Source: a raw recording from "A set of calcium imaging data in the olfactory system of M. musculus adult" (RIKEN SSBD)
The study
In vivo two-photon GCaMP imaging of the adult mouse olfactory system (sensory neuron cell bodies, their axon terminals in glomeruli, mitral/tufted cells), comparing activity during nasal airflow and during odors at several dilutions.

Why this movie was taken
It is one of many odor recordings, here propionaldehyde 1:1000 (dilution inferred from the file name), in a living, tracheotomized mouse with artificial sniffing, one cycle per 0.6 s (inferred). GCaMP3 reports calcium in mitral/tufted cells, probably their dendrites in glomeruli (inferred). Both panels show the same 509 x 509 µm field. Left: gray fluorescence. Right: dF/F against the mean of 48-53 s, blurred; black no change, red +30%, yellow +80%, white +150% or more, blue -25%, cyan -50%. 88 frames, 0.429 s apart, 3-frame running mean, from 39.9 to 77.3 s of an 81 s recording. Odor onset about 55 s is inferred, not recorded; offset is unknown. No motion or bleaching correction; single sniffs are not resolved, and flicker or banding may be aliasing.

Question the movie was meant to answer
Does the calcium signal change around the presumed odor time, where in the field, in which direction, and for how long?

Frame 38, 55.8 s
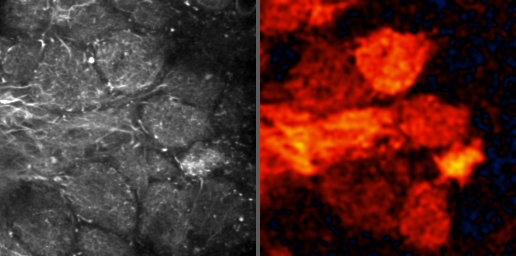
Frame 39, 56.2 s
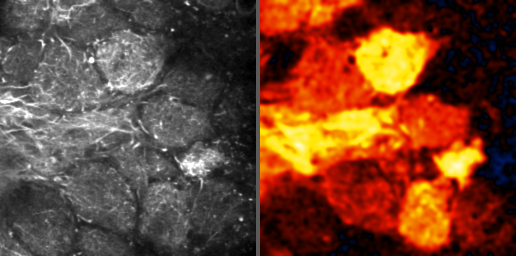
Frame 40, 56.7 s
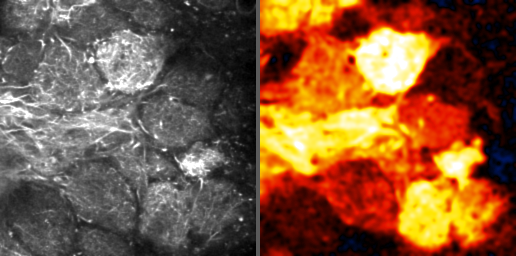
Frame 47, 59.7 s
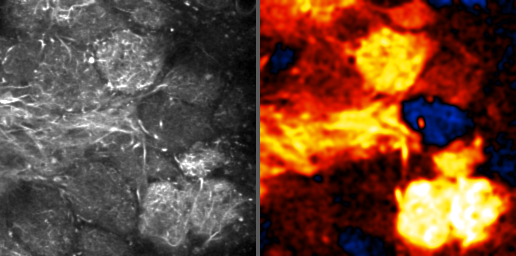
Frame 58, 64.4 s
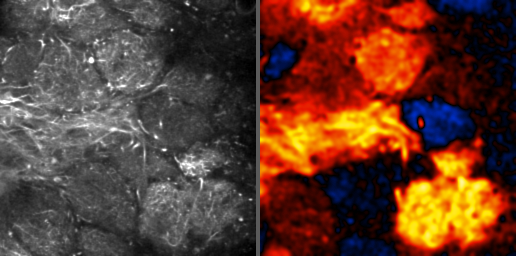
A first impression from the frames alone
Onset order and offset order do not fit one sensitivity ranking: the last strong recruit outlasts the early ones. Seen: the fibrous, small bright and large upper glomeruli are strongly active by 55.8 s and collapse between 67.4 and 69.6 s. The right member of the pair is near or slightly below reference at 55.8 s and strongly active only at 56.7 s, yet remains near +55% at 70.0 s and near +25% at 74.7 s. If residual odor on more sensitive receptors explained persistence, the persistent glomeruli would be expected to start early, and this one starts late. Inference: persistence may come from a different chemical or slow process. One candidate is a metabolite: nasal mucus enzymes convert some aldehydes to acids and alcohols and this alters mouse glomerular maps (established: Nagashima and Touhara, 2010), so propionic acid could arrive late and clear slowly. Slow receptor deactivation, delayed access in the epithelium or self-sustained tuft firing are alternatives. The left member started early, so the two may not share a mechanism.

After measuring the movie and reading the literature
Two late glomeruli outlast the odor
In three repeats of one odor in one mouse, two neighbouring units of the smell centre rose later than three strongly active ones, showed little sniff rhythm during the odor, and stayed active with a clearer sniff rhythm for at least several seconds after those three had switched off.

What cannot be tested comes first: there is no odor or sniff trace, dilution series, propionic acid, enzyme block, sensory-terminal movie or blank. The cause is therefore untested. All counts come from one field in one mouse, with three presentations.

The timing is real. In 3 of 3 trials the right member of the lower pair is near baseline when the fibrous, small bright and large upper glomeruli are already strongly active, and both pair members remain active after those three collapse. Two facts narrow the reader's claim. The left member starts with the fast group and persists most, so late start is not required. Within the pair, the earlier starter is also the longer lasting. A single ranking fails only between the pair and the fast three.

The pair also rises again at offset, clearly in 4 of 6 glomerulus-trials but weakly in trial 9.

Sniffs are not resolved, but a 0.6 s cycle should alias to 0.285 cycles per frame. That component is strong in the fast three during odor (9 of 9) and weak in the pair (6 of 6); weak is not absent, as 3 of 6 pass a nominal noise test. After offset it is clear in the pair in 6 of 6, and the difference remains at similar fluorescence. It is not a rule for all persistent glomeruli: a top-left patch that outlasts the odor goes the other way, and two others show no consistent change.

The running mean shrinks this component to a fifth and smears onset by about a frame, but does so equally before and after offset. Drift, clipping and scan order do not explain the results. The excerpt ends before the left member recovers.

My reading, at about 0.5, is that residual odor, or acid newly made from it, is renewed by each inhalation and acts on sensitive receptors whose input was too strong to follow sniffs during the odor. The nearest opened paper, PMC8059884, already reports prolonged post-odor input and loss of inhalation coherence with rising concentration, so regained coupling during clearance is expected. A preprint, PMC13684750, reports late, weakly modulated responses to esters and aldehydes in acid-sensitive glomeruli, and that the most ester-sensitive glomeruli are not the earliest. This undercuts the premise that sensitive glomeruli must start early and keeps metabolism open for the late start, although its lags are shorter. A slow tonic metabolite pool alone fits the post-odor rhythm poorly; sustained firing modulated by airflow is not excluded.

What is left as new is small: a within-trial rise in sniff coupling at offset, in one pair. The source paper could not be read and may plot these trials.

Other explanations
1) Slow tonic metabolite pool alone (reader's candidate), about 0.2. For: late and weakly coupled in odor, the signature PMC13684750 reports. Against: coupling rises after offset (6 of 6); reported lags 0.05-0.2 s against 0.4-1 s here; modelled decay sub-second.
2) Release from lateral inhibition or OFF response, about 0.15. For: rebound coincides with the fast group's collapse. Against: pair already active in odor; does not itself supply drive for many seconds.
3) Self-sustained tuft firing or slow receptor shut-off, about 0.1. Against: simple forms predict smooth decay. Not excluded, since airflow could modulate an internally sustained state.
4) Airflow responses enhanced after odor, about 0.05. Against: no sniff component above noise in the pair before odor.
5) Artefact, <0.03 for order and persistence, about 0.1 for the sniff-rhythm reading, because the rate is inferred and no sniff trace exists.

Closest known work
PMC8059884 (opened at passages), nearest: mitral/tufted glutamate input includes prolonged increases returning slowly after offset, tonic and sniff-coupled glomeruli side by side, and coherence falling with concentration. Differs: glutamate, concentrations compared between presentations; the passages read do not show coupling returning after offset within a trial.
PMC13684750 (preprint, opened): esters and aldehydes reach acid-sensitive glomeruli 50-200 ms late with weak modulation, and the most ester-sensitive glomeruli are not earliest. Differs: awake, natural breathing; no seconds-long persistence in passages read.
PMC13066794 (opened at passages): post-odor mitral/tufted activity lasting seconds, ON and OFF ensembles anticorrelated; here the pair is active in both.
PMC3578271 (opened at passages): OFF responses in juxtaglomerular cells.
PMC9352350 and PMC11908152 (opened): no offset result found with the words used. Nagashima and Touhara 2010: not opened, lead only.
Left as new: only the within-trial rise in coupling at offset in a late pair.

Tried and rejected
Drift <=0.2 px; clipping <=0.2% in the pair, about 4% in upper at peak in trial 9. Scan order: L and Rt share rows, scanned late, so it cannot create Rt's lag behind L; correcting rows in the half-rise maps kept the order. The 3-frame mean smears onset by about one frame and cuts the 0.285 component to 0.19 of its size, equally for all glomeruli and before and after offset, so it cannot make the contrast but makes weak coupling hard to see. The excerpt ends at 77.3 s, before L returns to baseline, so total duration is unknown. Frame aliasing creates the slow frequency; its assignment to sniffing is inferred.
Early inhibitory dip in Rt: -0.05 in trials 7 and 8, none in trial 9, not claimed. General rule 'late means persistent': block Spearman 0.48-0.59, but blocks are not independent and L breaks it. 'Uncoupled means persistent' (Spearman -0.50 to -0.76): same dependence, and top-left is a counterexample. Constant phase across trials (L-post minus fibrous-odor 2.77, 2.50, 2.50 rad) is suggestive only, as it depends on the assumed frequency.

